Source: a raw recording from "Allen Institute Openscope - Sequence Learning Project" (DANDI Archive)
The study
Head-fixed mice on a running wheel passively watch three 2 s greyscale natural movie clips (A, B, C) while two-photon imaging covers four visual cortical areas at two depths each. Random-order sessions precede and follow training on the fixed order A-B-C. The project asks whether cortical neurons come to predict a learned sequence, and whether this is common to several areas.

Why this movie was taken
It is one stretch of a random-order session after 3 recorded training sessions, not chosen for its content. Awake male mouse 684475, 108 days old (Cux2-CreERT2;Camk2a-tTA;Ai93), anteromedial visual cortex (AM), 165 µm deep, 35 min in. GCaMP6f in upper-layer excitatory neurons brightens when a cell fires. Left: fluorescence. Right: dF/F against each pixel's clip median, 0% black to +24% white; flickering speckle is noise. 142 frames, about 0.42 s apart (4 raw frames averaged), 59.26 s; 1.21 µm per pixel; smoothed, motion-corrected by the authors. Running speed 0 throughout. Onsets (s), back to back: A 2.8, 6.8, 8.8, 14.8, 16.8, 18.8, 24.8, 32.8, 34.8, 50.8, 52.8; B -1.2, 10.8, 12.8, 20.8, 30.8, 42.8, 58.8; C 28.8, 36.8, 40.8, 48.8, 54.8, 56.8; grey 0.8, 4.8, 22.8, 26.8, 38.8, 44.8, 46.8.

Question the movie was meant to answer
Which cells, if any, change in fluorescence, when, and is there any relation to the clips or grey screen?

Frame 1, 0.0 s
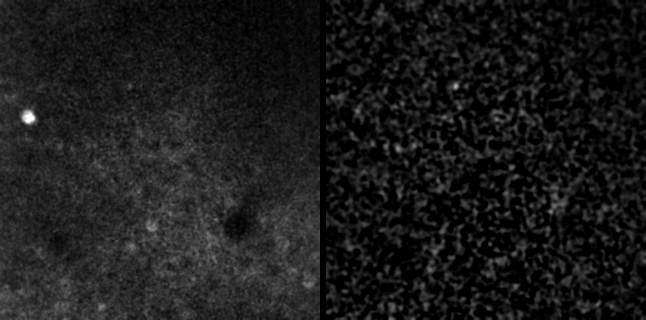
This field holds layer 2/3 excitatory neurons of AM, a higher visual area, carrying GCaMP6f. When such a neuron fires, voltage-gated channels admit calcium, which binds the sensor's calmodulin and raises fluorescence. In other work the signal rises within about 0.1 s and fades over several hundred milliseconds, so each 0.42 s frame blurs spikes into one transient. The haze between somata is mostly neuropil, the dendrites and axons of labelled cells, and the round dark gaps are probably blood vessels, which hold no sensor. AM combines input from primary visual cortex and other areas with behavioural state. The experiment asks whether neurons here follow particular clips, or carry a trace of the trained A-B-C order when that order is shuffled.

Clip B is on screen, the mouse is still, and the population looks quiet. Only a few somata stand out, some as faint rings, as expected when sensor fills cytoplasm but not nucleus. One compact cell is far brighter, yet its dF/F is not clearly raised, so its brightness is a standing baseline, perhaps from high expression or high resting calcium, and not a response now. A weak dF/F patch beside the larger vessel, without a soma outline, could be neuropil activity or noise.

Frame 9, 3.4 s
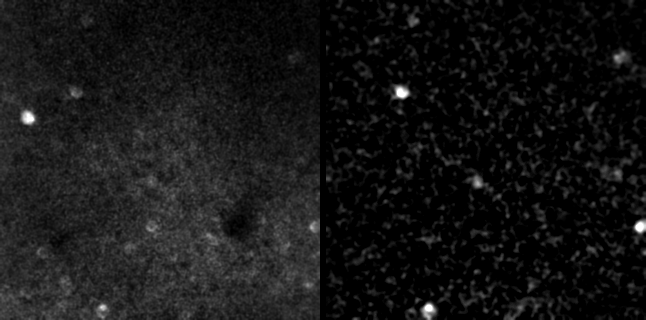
A small, scattered group of AM neurons becomes active around the switch from grey screen to clip A at 2.8 s. During grey the somata stay mostly quiet, apart from brief points smaller than a soma, possibly dendrites or axonal boutons. One cell near the bottom edge breaks this quiet, already bright at 2.1 s, 1.3 s into grey and before the clip. It is strongest at 2.5-2.9 s and fading by 3.4 s, so clip A cannot have started its transient. Spontaneous firing, a late response to grey or anticipation all remain possible.

At 2.9 s several other somata have brightened. The cell beside the standing bright one and a cell at the right edge keep rising to 3.4 s, as does a dim soma in the upper right, while a central cell is already dimming and a soma near the top edge is only weakly raised. Such sparse, staggered recruitment would fit visual drive from clip A onset, but one presentation cannot separate clip preference from a general response to grey ending. The standing bright cell shows no clear transient, consistent with high baseline.

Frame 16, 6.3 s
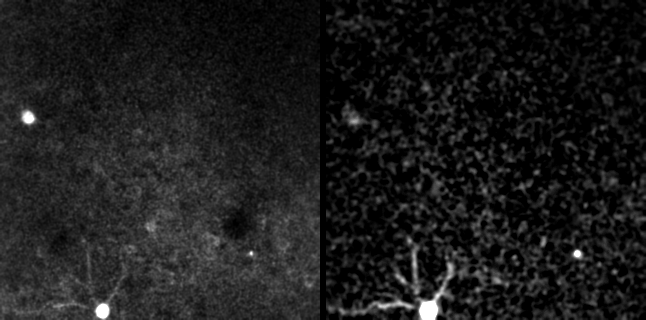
The response at the start of clip A was brief. By 3.8 s, with the clip still running, the active somata have dropped to near baseline in one frame, except the bottom-edge neuron, which keeps a small residue. That is fast but possible for GCaMP6f after a few spikes. A ring-shaped cell brightens only at 3.8 s, then the field stays quiet past the switch to grey at 4.8 s.

During grey, the bottom-edge neuron fires again. It is weak at 5.5 s, strong at 5.9 s, and by 6.3 s very bright with its dendrites lit up. Such calcium along the branches suggests a burst, probably with spikes backpropagating into the dendrites. It has again started within grey, here 0.7 s after grey began and well before clip A at 6.8 s, as it did 1.3 s into grey at 2.1 s. That favours a grey response or anticipation, but two events could be chance.

A subsomatic point near the larger vessel, perhaps a dendrite or bouton, is also active. The standing bright cell shows a modest rise at 5.9 s, so it is not silent.

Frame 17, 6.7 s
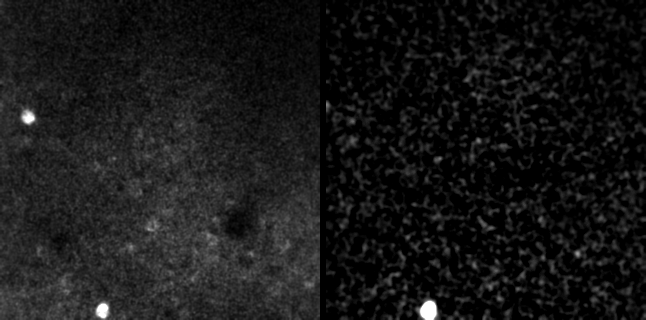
The burst in the bottom-edge neuron is ending, and its calcium signal is lost from the dendrites before the soma. Within one frame the lit branches fall into the background, while the soma stays bright and above the top of the dF/F scale. Thin dendrites have more membrane per volume, so pumps and exchangers probably clear their calcium faster than the bulkier soma, where sensor also stays calcium-bound longer. A slight focus shift could also hide thin branches. The standing bright cell's modest rise is gone and the background dF/F is lower, which could mean either a shift or falling neuropil activity.

The point near the larger vessel also drops from very bright to barely visible, fitting a brief event in a small compartment, with the same caution about focus.

No new soma clearly joins in. With clip A starting at about 6.8 s, this frame is too early to judge a response to it.

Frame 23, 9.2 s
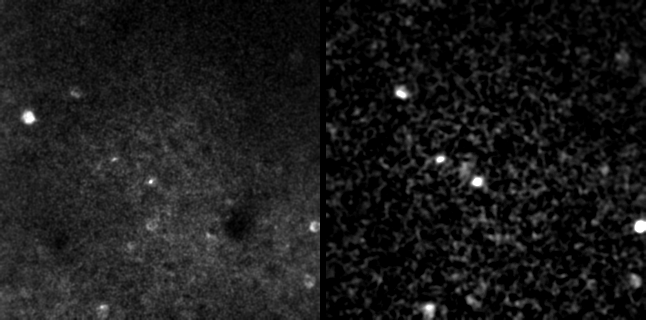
A small group of AM neurons fires again at each clip A onset, and the second onset comes without any grey before it. About 0.3 s after the 6.8 s onset, the cell beside the standing bright one, a central point and the right-edge cell brighten weakly, and by 7.6 s they have faded. All three return, much stronger, at 9.2 s, after A has followed A at 8.8 s, and a second small point joins them. The three also responded near 2.8 s, so the end of grey is not required. Early features of clip A or any abrupt scene change could drive them; clips B and C must decide.

Mid-clip, a lower-right soma peaks at 8.0 s and a lower-central ring at 8.4 s, with a short lit process, perhaps tuned to later scenes.

The bottom-edge neuron decays, then fires again by 8.8 s. With no grey present, a late grey response cannot explain all its events. The two central points measure about 6-7 µm across, against 11-12 µm for the active somata, so they are probably dendrites cut in cross-section.

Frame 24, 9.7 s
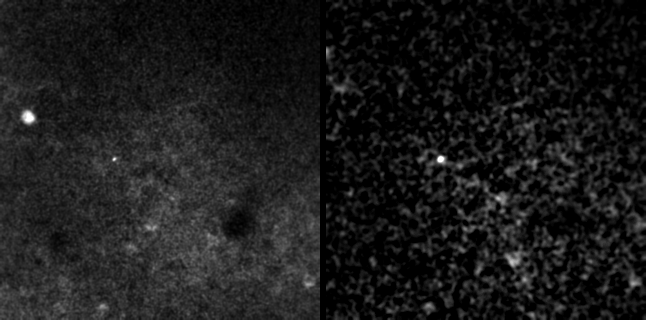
The AM neurons' response to the second clip A onset ends while the clip is still running. About 0.9 s after onset, the cell beside the standing bright one and one of the two central points have dropped from the top of the dF/F scale to background, and the right-edge cell keeps only about 7%. As after the first onset, this suggests a short burst of spikes early in the clip, followed by calcium removal through pumps and exchangers. Adaptation or local inhibition may end the firing, but calcium imaging alone cannot show which. The bottom-edge neuron is also fading.

The central point nearer the standing bright cell stays very bright. The two points can therefore differ in their time course, so they probably belong to different neurons or to dendrites with separate calcium events. A focus change could help explain the abrupt losses, though this small structure staying visible argues against a large one. Toward the lower centre, one diffuse patch rises to about 13% dF/F, clear of the noise, and could be a weakly active soma or neuropil; the fainter patches around it are less certain.

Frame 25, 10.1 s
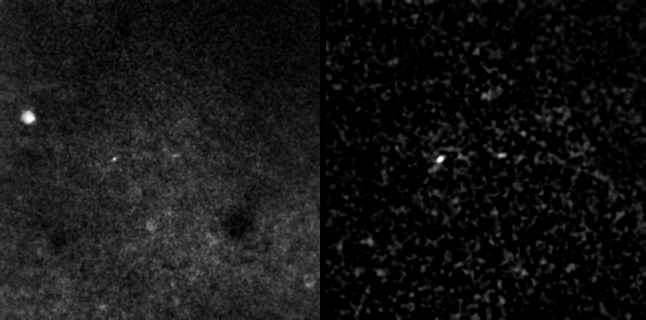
The field returns to near rest in the last second of clip A, while calcium persists in one small central structure. The central point nearer the standing bright cell has stayed bright since the onset response, long after its neighbours decayed, which suggests renewed firing or slow local clearance. It now looks elongated, with a faint thin process running from it, so it is more likely a piece of dendrite, or possibly axon, than an isolated bouton.

To its right, another short, elongated structure brightens that was not raised at 9.7 s. It is much smaller than a soma and appears about 1.3 s into the clip, so it could be a dendrite driven by a later scene, or a spontaneous event.

The diffuse lower-central patches and general background dF/F fall together, and the bottom-edge neuron is back near baseline. Neuropil activity has probably dropped, but a slight focus shift could do the same, and could also bring the thin processes into view.

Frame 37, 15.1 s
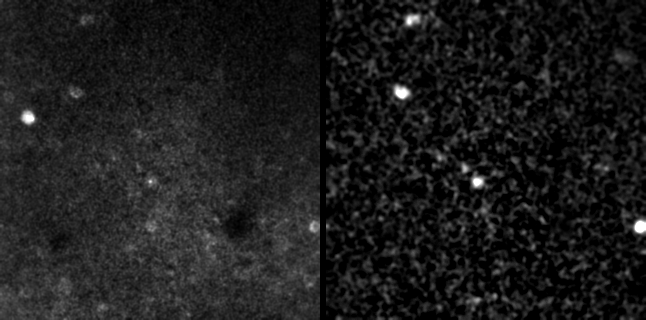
The clip A onset ensemble fires again. About 0.3 s after A replaces B at 14.8 s, the cell beside the standing bright one, the right-edge cell and the central point farther from the standing bright cell are all strongly raised, with the top-edge soma, only weak at 2.9 s, now strong. No such group is raised at any time during the two clips B. This favours early features of A over any abrupt scene change, with C untested. The group has now fired at A after grey, A and B, so the preceding stimulus is not decisive.

Other cells fire in B. A small upper-right cell brightens 1.4 s into the first B and more strongly 1.9 s into the second, and a cell at the lower-right edge 1.4-1.5 s into each, so both are candidates for B's later scenes.

The central structure nearer the standing bright cell behaves differently. It flashes repeatedly from late A through both Bs, peaking at 10.5, 12.2, 13.0 and 14.3 s, and is fading at A onset, so it is probably separately driven.

The bottom-edge neuron shows no strong transient before this A, which weakens anticipation.

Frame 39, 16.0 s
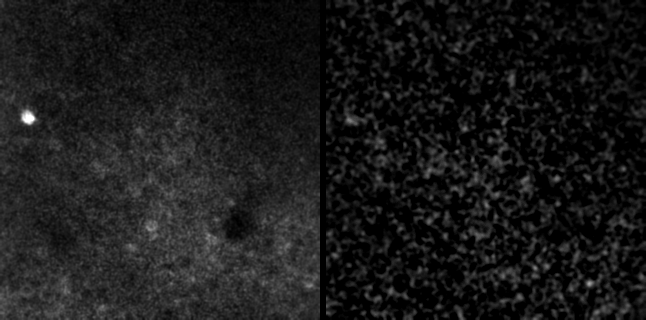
The clip A onset ensemble falls silent again while the clip is still running, repeating the brief responses to earlier A onsets. By 15.6 s, about 0.8 s after onset, the cell beside the standing bright one, the right-edge cell and the top-edge soma retain only a weak trace, and the central point is nearly lost. By 16.0 s all are at background. The residue in the somata fits a short burst near onset, then calcium extrusion and sensor unbinding without much renewed firing; the thin central structure probably clears faster. The smaller vessel is less crisp by 16.0 s, so a slight focus shift may sharpen the drop, but its recurrence at this clip phase favours real decay.

The lower-right soma that peaked 1.2 s into A at 8.0 s shows no comparable response at the same phase now. Only a weak small spot is raised in that region, close to noise. The soma's earlier event may have been spontaneous, or its tuning unreliable. The standing bright cell's slight dF/F rise is also inconclusive.

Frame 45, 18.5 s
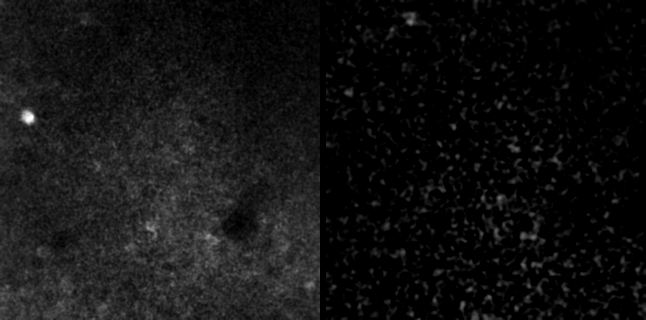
The clip A onset ensemble fails to appear this time, so its response is not reliable. From 16.8 to 18.5 s, through the whole of an A that followed A, the cell beside the standing bright one, the right-edge cell and the central point stay near background. Simple repetition suppression is a poor explanation, because the same repeat at 8.8 s gave a strong response. Fluctuating cortical state or attention may gate the cells even in this still mouse.

Two other neurons brighten instead at 17.2 s, one beside each vessel. The one by the smaller vessel, also weakly raised 0.8 s into A at 7.6 s, fades by 17.7 s, while the one by the larger vessel retains a weaker signal. They may encode early A, but the evidence is thin.

The lower-right soma that peaked at 8.0 s brightens at 16.8 s and again at 18.1 s. The later event, 1.3 s into A, matches its earlier phase of the clip and partly revives late-scene tuning. The top-edge soma active at 15.1 s brightens at 18.5 s, before the next A, so onset alone does not drive it.

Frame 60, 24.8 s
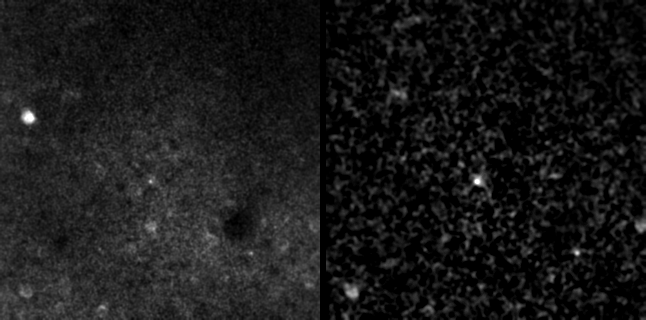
The clip A ensemble begins to return after missing a second onset. In the third A in a row its core members stay at background throughout; only the top-edge soma answers, peaking at 18.9 s. At 24.8 s, after B and grey, the right-edge cell, a central point and the cell beside the standing bright one are raised. Recovery after 4 s without A partly revives adaptation, but the strong repeat response at 8.8 s still argues against simple repetition suppression, and fluctuating cortical state remains possible. This frame coincides with A onset, so its averaging window may include the first spikes, but anticipatory or late-grey firing is not excluded.

Other neurons fire in between. The lower-right soma fires strongly at 20.2 s, 1.4 s into A, close to its phase at 8.0 and 18.1 s, so tuning to mid-A scenes is plausible. A left-edge cell brightens 0.6 s into B, and the upper-right cell again 1.9 s into B, as at 14.7 s. Late in grey, at 24.4 s, a lower-left ring-shaped soma and a small point near the larger vessel are bright and already declining by 24.8 s, and the bottom-edge neuron rises weakly, for the third time during grey.

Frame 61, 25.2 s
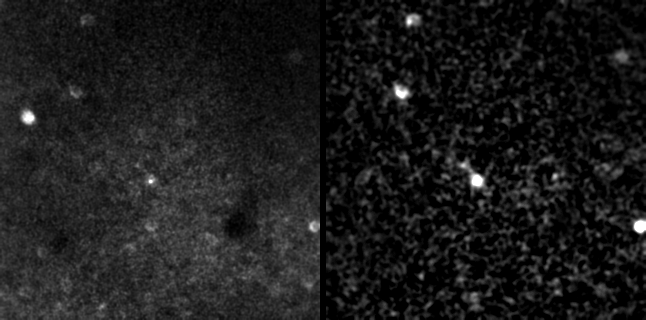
The clip A onset ensemble now fires strongly, confirming its return. By about 0.4 s into A, the cell beside the standing bright one, the right-edge cell and the central point have all risen well beyond their 24.8 s levels, and the top-edge soma from 14.8 s joins them. This growth after onset favours visual drive by early A. The weaker signal at 24.8 s was probably the start of the same response, though some late-grey firing could still have preceded it. A fainter upper-right soma also brightens, as it did with the group at 3.4, 9.2 and 15.1 s, so it is probably a dim member.

The lower-left ring-shaped soma and the small point near the larger vessel fall to background as the ensemble rises. They do not share its timing and more likely fired at the end of grey or spontaneously.

A faint process and a second weak spot extend from the central point, as they did more faintly at 15.1 s, so calcium is probably entering a stretch of dendrite. The standing bright cell shows no clear transient, which argues against a field-wide brightness change.

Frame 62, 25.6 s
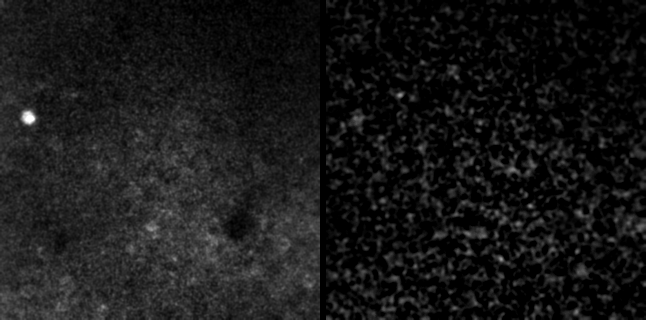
The clip A onset ensemble shuts off again while the clip is still running. By about 0.8 s after onset, the right-edge cell, the top-edge soma and the central point with its attached process have lost their signal. The cell beside the standing bright one keeps only a small residue, and the fainter upper-right soma also falls silent. At the same phase after the 14.8 s onset, several somata still held a weak trace, so this burst may have ended slightly earlier or involved fewer late spikes. Calcium extrusion and sensor unbinding can explain such a fall within one frame only if firing has almost stopped.

The lower-central ring and the larger vessel remain recognisable, which argues against a large focus change, though a small one could sharpen the drop. No new cell clearly takes over. Weak diffuse lower-central patches and a slight rise at the standing bright cell are close to noise. The ensemble therefore appears to signal the start of A, not its whole duration.

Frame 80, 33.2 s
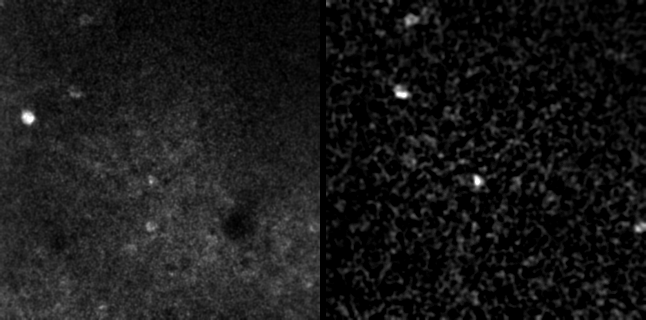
The clip A onset ensemble fires again after staying silent through the first clip C tested. By 33.2 s, about 0.4 s after A replaces B, the cell beside the standing bright one, the right-edge cell, the top-edge soma and the central point are all raised. None of them rises at any time during C or B, so this favours early features of A over generic scene change. Training placed C before A, yet the response here follows B, so the learned predecessor is not required.

Other neurons follow other clips. A soma below the standing bright cell and one just above the larger vessel fire 0.6 s into C, candidates for early C on one trial. A central cell about 11 µm across, soma-sized, flares at 30.7 s, just as C ends, stays saturated at 31.1 s and fades by 31.5 s. A thin process leaves it and a spot about 70 µm away lights with it, so calcium probably enters its dendrites. The left-edge cell from 21.4 s fires again 0.7 s into B, now strongly, with a cell at the upper-left corner; both are candidates for early B.

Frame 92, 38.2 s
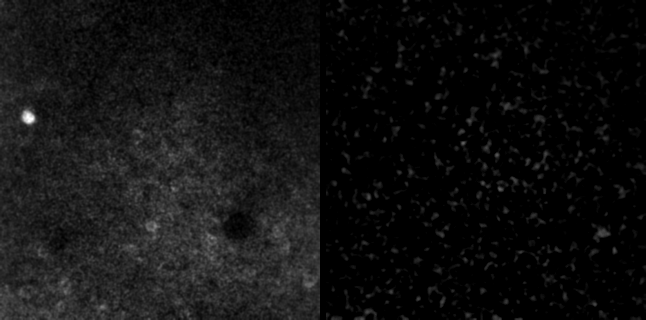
The clip A onset ensemble fires to a repeat of A, then falls silent through clip C. By 33.6 s, 0.8 s after the first onset, its members are back near baseline. At 35.3 s, 0.5 s after A follows A, the cell beside the standing bright one and the right-edge cell are strongly raised and the central point weakly, while the top-edge soma is not. Compared with 33.2 s the right-edge cell is stronger and the central point weaker, so the cells vary individually and the group is not simply suppressed by repetition. By 35.7 s only a doubtful trace remains.

At 36.6 s, late in A, a point far smaller than a soma flashes below the lower-central ring and is gone by 37.0 s, probably a local calcium event in a dendrite or bouton.

In C the ensemble stays silent, supporting its preference for A. The soma just above the larger vessel rises at 37.4-37.8 s, 0.6-1.0 s into C, weaker than at 29.4 s but at a matching phase, which supports early-C tuning. The soma below the standing bright cell does not. By 38.2 s a ring-shaped soma right of the larger vessel is weakly raised while the background dips, probably quieter neuropil.

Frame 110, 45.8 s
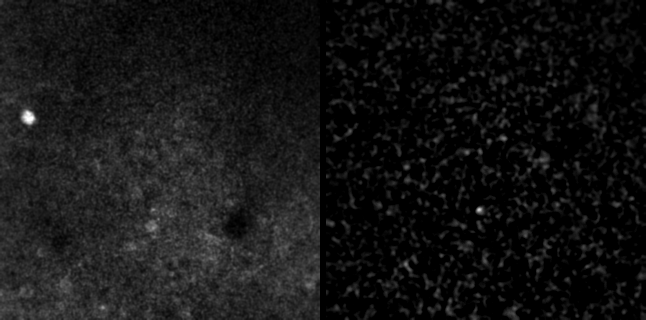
With no clip A in this stretch, AM activity passes to other sparse neurons, and one of them follows clip C. The central cell from 30.7 s fires at 38.7 s, again just as C ends, and fades through 39.5 s in grey. It rests until 42.0 s, brightens 1.2 s into the next C, peaks near the switch to B at 42.8 s and has almost decayed by 43.7 s. Both events start late in C and outlast it, whether grey or B follows, so the signal during grey and B is mostly the tail of late-C firing. Each time the spot about 70 µm away lights with it, supporting a shared dendrite.

The left-edge cell fires 0.5 s into B, and the upper-left corner cell more weakly at 43.7 s, as both did in the previous B, so early-B tuning gains support. Other events are single so far or fall in grey: two lower-left somata at 39.1 s, one of which also fired late in grey at 24.4 s, a cell at 44.1 s in mid-B, a lower-central patch at 44.6 s late in B, and a lower-left soma, strong, at 45.4 s. Tiny flashes near the larger vessel at 42.0 s and above the lower-central ring at 45.8 s are probably dendrites or boutons.

The A onset ensemble stays silent throughout, supporting its preference for A.

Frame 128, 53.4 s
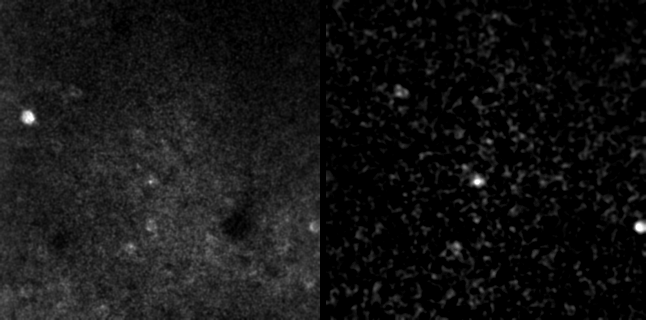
The clip A onset ensemble fires at both onsets of another A-A pair. About 0.1 s after C gives way to A at 50.8 s, the neighbour of the standing bright cell is weakly raised, and by 51.3 s it, the right-edge cell, the central point and the upper-right soma are strong and the top-edge soma weak. This is A after its trained predecessor, yet the response is about as large as after B at 15.1 s, so it shows no obvious sequence effect. At 53.0-53.4 s, into the second A, the right-edge cell and central point are strong and the neighbour weaker. As at 8.8 and 34.8 s, this argues against simple repetition suppression.

A ring-shaped soma right of the larger vessel fires once, 1.3 s into A; it lies about 55 µm from the lower-right soma of 8.0 s, so it is another cell.

The soma just above the larger vessel is active 0.4-0.8 s into C, as near 29.4 and 37.8 s, supporting early-C tuning. The central late-C cell stays silent at the end of this C, so it can fail. The bottom-edge neuron fires at 48.8 s, as 4 s of grey gives way to C, fitting a late grey response. A soma below the standing bright cell fires in grey at 48.3 s, about 30 µm from the one active at 29.4 s.

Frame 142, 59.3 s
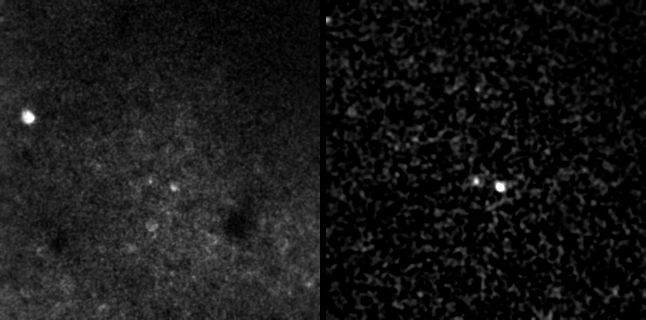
The AM field passes from the clip A ensemble to the central cell that fires at the end of clip C. The ensemble is silent by 53.8 s, 1.0 s into A, and stays silent through both clips C, so preference for A over scene change gains support.

The central cell brightens at 56.3 s, 1.5 s into the first C, peaks at 56.7 s, and decays from 57.2 s in the second C to rest by 58.0 s. It stays at rest until 58.8 s, when it fires again just as the second C ends, and is fading by 59.3 s, 0.5 s into B. Its distant dendritic spot lights at both peaks. It has now fired at the end of five of six C clips, starting 1.2-2.0 s after C onset and at no other time, whether grey, B or C came next. A response to C's last scenes explains this best; expectation of the trained next clip is not excluded.

At 59.3 s a weaker point lights where the ensemble's central point lies, so that structure is not exclusive to A, though its partners stay silent. A left-edge cell brightens at 58.4 s and fades through 58.8 s.

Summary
Layer 2/3 excitatory neurons of AM combine visual input with behavioural state. When one fires, calcium enters and GCaMP6f brightens, then pumps and exchangers restore rest. Activity here was sparse and brief, and several neurons kept to one phase of one clip. A small ensemble (the neighbour of the standing bright cell, the right-edge cell, a central point, a dim upper-right soma and often a top-edge soma) fired within about 0.6 s of 9 of the 11 clip A onsets and was usually near baseline within a second, so probably only a few spikes mark A's start. Its core members failed at 16.8 and 18.8 s. A central cell fired at the end of five of six clips C (30.7, 38.7, 42.0, 56.3, 58.8 s), starting 1.2-2.0 s after C onset, with a dendritic spot about 70 µm away lighting with it. A soma above the larger vessel fired early in at least three clips C. The bottom-edge neuron fired mainly in grey, with its dendrites lit at 6.3 s.

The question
Yes, individual cells clearly change, and several relate to the clips. The strongest case is the ensemble's response to early A, after grey, A, B or C; it fired as a group at no B, C or grey onset. Preference is not exclusive for every member: at 59.3 s, in B, the central point's location lights, and the top-edge soma rises late in A at 18.5 s. The central cell follows late C. A left-edge cell (21.4, 31.5, 43.3 s) and an upper-left corner cell favour early B, and a small upper-right cell late B (12.2, 14.7, 22.7 s), each on few trials. The bottom-edge neuron rose during or at the end of four of seven grey screens, once weakly, but also at 8.8 s without grey. In a recording of the same field the next day, the ensemble fired at all six A onsets, the central cell at the end of all nine clips C and the bottom-edge neuron in five of six greys, so these preferences last. Sequence prediction cannot be judged without data from before training and many more trials.

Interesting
1. The core A response failed twice in succession (16.8, 18.8 s). Clear repeat responses at 9.2, 35.3 and 53.4 s argue against simple repetition suppression; arousal may gate the cells. In V1, movie responses keep their timing while their gain varies across weeks [PMC8397750]. The resting tissue pattern did not visibly change during the failures, though a small depth shift cannot be excluded. Confidence in a neural cause is moderate. Pupil size, axial-motion estimates and many A-after-A trials would test it.

2. The central cell fires late in C whatever follows (grey, B or C). This fits tuning to C's last scenes better than expectation of the trained next clip, A. Confidence in late-C tuning is high, helped by the next-day recording; its origin is open, because the cell already fired around the C-to-A switch in a training session six days earlier, though after some 150 repeats. Naive recordings and a truncated C would separate these.

3. The standing bright cell is filled without a dark nucleus and shows only weak rises here. In that earlier training session it did fire once, decaying over more than 1.5 s, slower than its neighbours. It probably has excess or nuclear sensor; in other work, nuclear filling accompanies unhealthy overexpression [PMC4177405]. Confidence is moderate. A z-stack, baseline tracking across days and targeted recording would test this.

